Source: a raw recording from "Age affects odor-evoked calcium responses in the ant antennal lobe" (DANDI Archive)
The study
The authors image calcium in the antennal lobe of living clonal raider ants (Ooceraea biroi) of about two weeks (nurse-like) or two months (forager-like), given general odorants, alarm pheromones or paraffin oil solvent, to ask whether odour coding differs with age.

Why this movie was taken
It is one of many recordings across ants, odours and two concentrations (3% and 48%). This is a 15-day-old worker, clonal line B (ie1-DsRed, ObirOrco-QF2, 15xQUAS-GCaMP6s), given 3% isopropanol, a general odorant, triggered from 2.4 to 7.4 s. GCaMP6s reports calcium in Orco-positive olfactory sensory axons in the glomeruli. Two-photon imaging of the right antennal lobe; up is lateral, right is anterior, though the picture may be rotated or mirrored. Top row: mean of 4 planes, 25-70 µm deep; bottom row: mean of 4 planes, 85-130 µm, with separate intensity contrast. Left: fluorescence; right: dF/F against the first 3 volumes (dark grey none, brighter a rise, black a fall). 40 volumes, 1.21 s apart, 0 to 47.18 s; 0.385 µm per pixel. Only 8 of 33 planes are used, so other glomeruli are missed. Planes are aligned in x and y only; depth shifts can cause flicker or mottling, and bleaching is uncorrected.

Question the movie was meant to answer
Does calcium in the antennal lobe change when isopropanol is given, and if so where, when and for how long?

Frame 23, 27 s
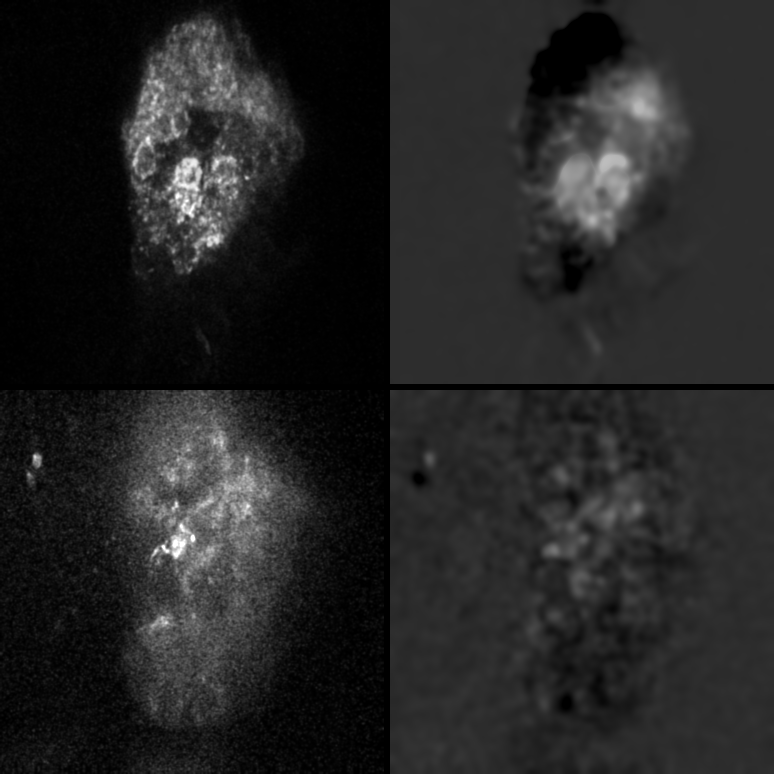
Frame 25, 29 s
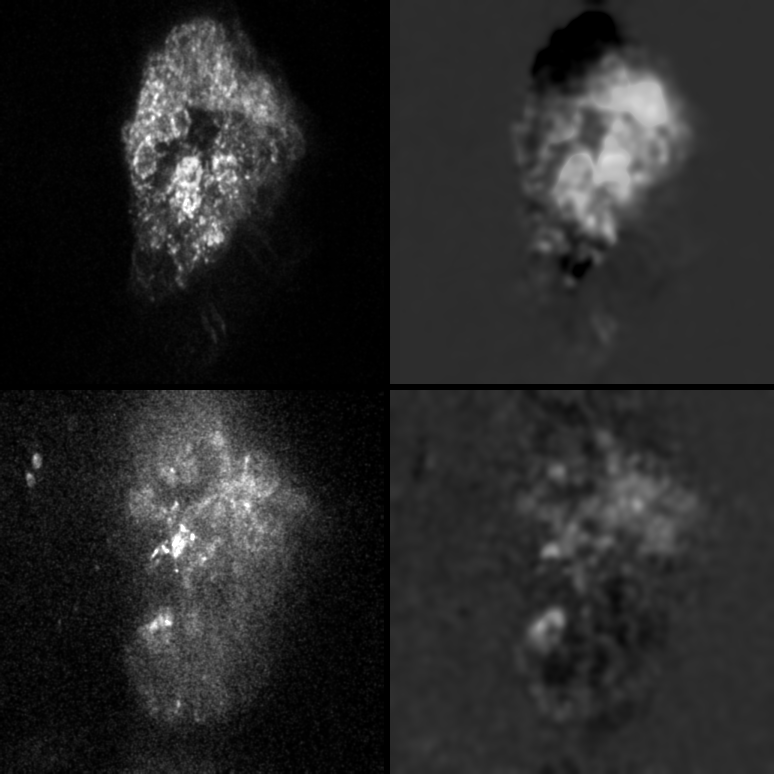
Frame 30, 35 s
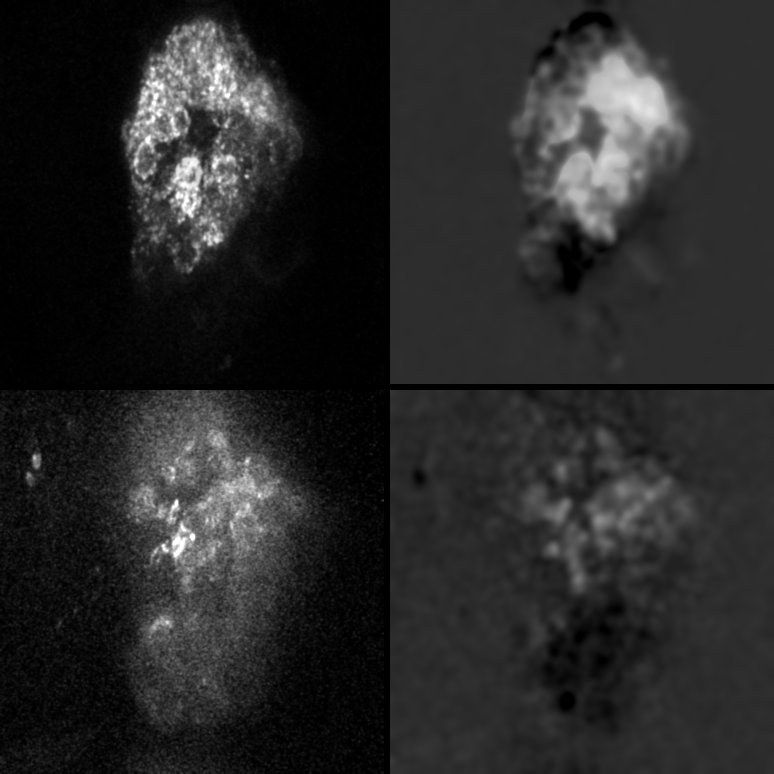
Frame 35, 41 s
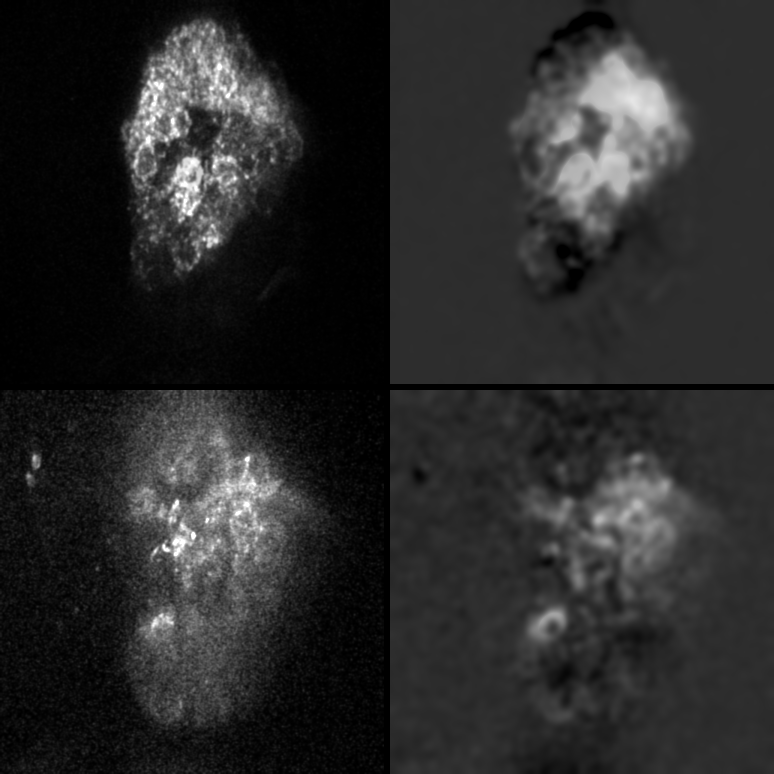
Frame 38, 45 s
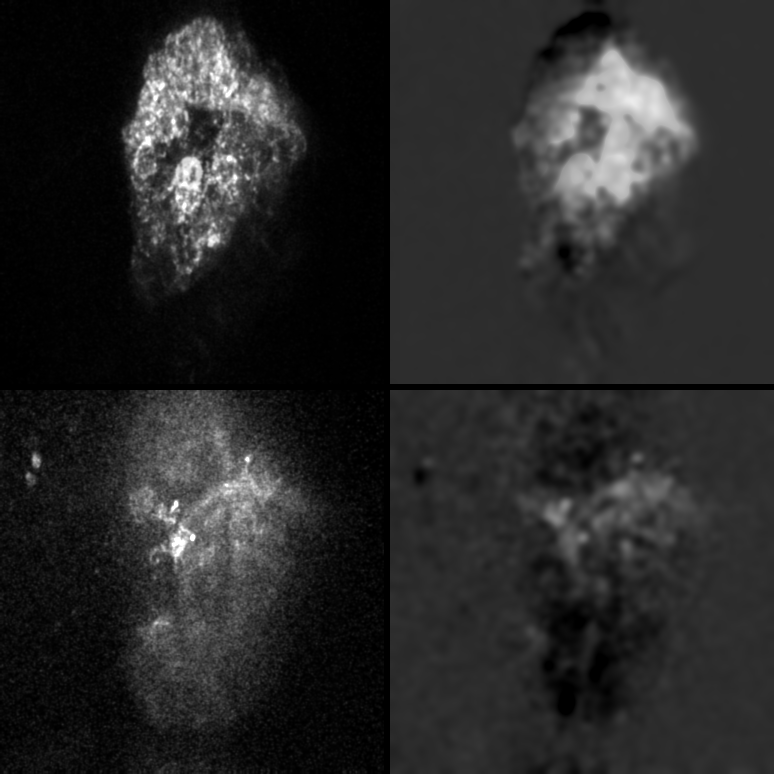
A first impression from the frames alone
A large rise crosses the lobe in a few seconds, stops short of the medial end and holds to the end of the movie. Signal rises from about 23 s in the central pair, then in the anterolateral flank, which doubles by 29 s and stays near 2.5 times its start, then laterally by 29 to 30 s. Fine glomerular patterns persist, so depth shift is not the main cause. The onset is about 15 s after the odour closes, and the plateau barely decays. My leading explanation is a light path clearing over tissue that began dim and hazy. Alternatives are recovery from suppressed terminal calcium, or a slow spread of depolarisation among neighbouring axons, for example through extracellular potassium or failing glial buffering. Spreading depolarisation is known in insect nervous tissue, but nothing here identifies it.

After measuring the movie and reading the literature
A passing shadow probably clears from an ant's brain
In one recording, a late brightening that sweeps across an ant's smell centre looks like brain activity, but more probably something above the tissue had been dimming part of the view and then moved away, although no calcium-independent label was available to prove it.

In one of six movies, olfactory axons in the shallow antennal lobe appear to brighten in a wave well after isopropanol ends. The event is real in the fluorescence, not only in dF/F. The central pair climbs from about 20 s to 1.7-1.9 times its start, the anterolateral flank reaches about 2.3, and the medial end does not rise. Laterally the account changes: the tissue loses about 40% over the first 22 s and then recovers. The half-rise moves from medial to lateral at about 11 um/s between 24 and 30 s. None of five other movies, three of them 3% isopropanol, shows anything comparable.

No calcium-independent channel exists here, so the cause is not proven. The most useful evidence is the same ant in other trials. Against four reference averages from two movies, the end of this recording is flatter than its start in four of four. The start carries a broad dim area of about 2000-2700 um2 that shifts laterally and is gone by 34 s. So the movie mainly shows a deficit lifting, although the anterolateral flank ends 11-13% above the rest for three of the four references.

A light-path obstruction moving off fits this best, at about 75%. Laterally, fine detail is lost and regained with brightness, dim pixels brighten nearly as much as bright axons, and deep planes show a weaker version of the map. The persistent axon pattern argues against a pure depth shift.

Several measurements do not help. Sharpening is clear in one of four regions, absent in the central pair, and this measure varies in movies without the event. Lateral detail in the bright reference trial is no finer than at this movie's dim start. Edge width does not change. I first counted the smooth gain map against calcium, but simulated fronts stepping at glomerulus-sized borders look equally smooth, so I withdraw that. A calcium front therefore keeps about 13%, and depth change about 10%.

Averaging four planes could hide a tilt, and a dim baseline exaggerates dF/F. The passages read in the source paper do not mention the event; it did exclude some trials for motion artifacts. Regional non-calcium intensity changes from intervening tissue are already described in fly larvae and from vessels in mouse, and air sacs block fly imaging. Locust spreading depression travels faster. What remains is a caution: dF/F against three early volumes can turn such a clearing into an apparent sustained response.

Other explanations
Depth shift or tilt alone (~10%). For: depth motion is uncorrected, deep medial flicker is seen, and the ethylpyrazine movie sits at a different position. Against: the fine pattern stays correlated with the end state (0.82-0.89 across four regions), whereas the next-listed same-ant movie drifts to 0.19-0.42 with smaller brightness change.
Real calcium change: recovery of suppressed terminals, or a spreading depolarisation (~13%). For: GCaMP signal, ordered front, lasting plateau, slightly larger gain in bright axon pixels, central pair brightens without sharpening, border test not excluding it. Against: start abnormal rather than end; lateral detail lost and regained; front ~0.65 mm/min, slower than 2.4 mm/min for locust potassium surges (another species, weak).
Delayed isopropanol response (~2%). Against: lobe already dim at 0 s; no such rise in 3 of 3 other 3% isopropanol movies; front starts ~17 s after the odour closes, though the central pair climbs from ~20 s.
Laser or detector gain (<1%). Against: regional and travelling; off-tissue background 3.3 to 3.5.

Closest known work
Nearest, opened (passages): PMC12214772, fly larvae, where posture and intervening scattering tissue cause spatially inhomogeneous intensity changes even from calcium-insensitive protein, corrected by a smooth multiplier from a red channel. Same: regional non-calcium gain change in an insect under two-photon. Differs: crawling larvae with a control channel. Left as new: only one ant antennal-lobe example with an ordered clearance, not a new kind.
PMC12119086, opened (passages): mouse vessels occlude two-photon signal anywhere in the light cone. Same kind of cause; different tissue and time course.
PMC8846588, opened (passages): air sacs under fly cuticle block multiphoton imaging. Plausible obstruction, but static.
PMC2137934, opened (passages): locust potassium surges, 2.4 mm/min, half-width 64 s. Same: spreading and lasting. Differs: faster, induced, electrode-measured.
PMC10334690: tried, not available. PMC13733831: opened, short record, no matching passage.

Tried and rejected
Smoothness and contours crossing glomeruli, used in my first version as evidence against calcium, is withdrawn: synthetic glomerular steps pass the same test. Edge width: uninformative. Simple local-contrast index: confounded by noise, replaced by cross-volume spectra. First onset fit distorted. First script failed. Medial deep brightening at 5-6 s not pursued; similar flickers at 1, 4 and 13-15 s. Effect of processing: dF/F uses only the first 3 volumes, so a dim start inflates the rise, but the rise is also in the fluorescence panel. Averaging 4 planes hides depth and could blend a tilt; rigid xy alignment cannot make a regional two-fold change; fixed contrast excludes display rescaling.

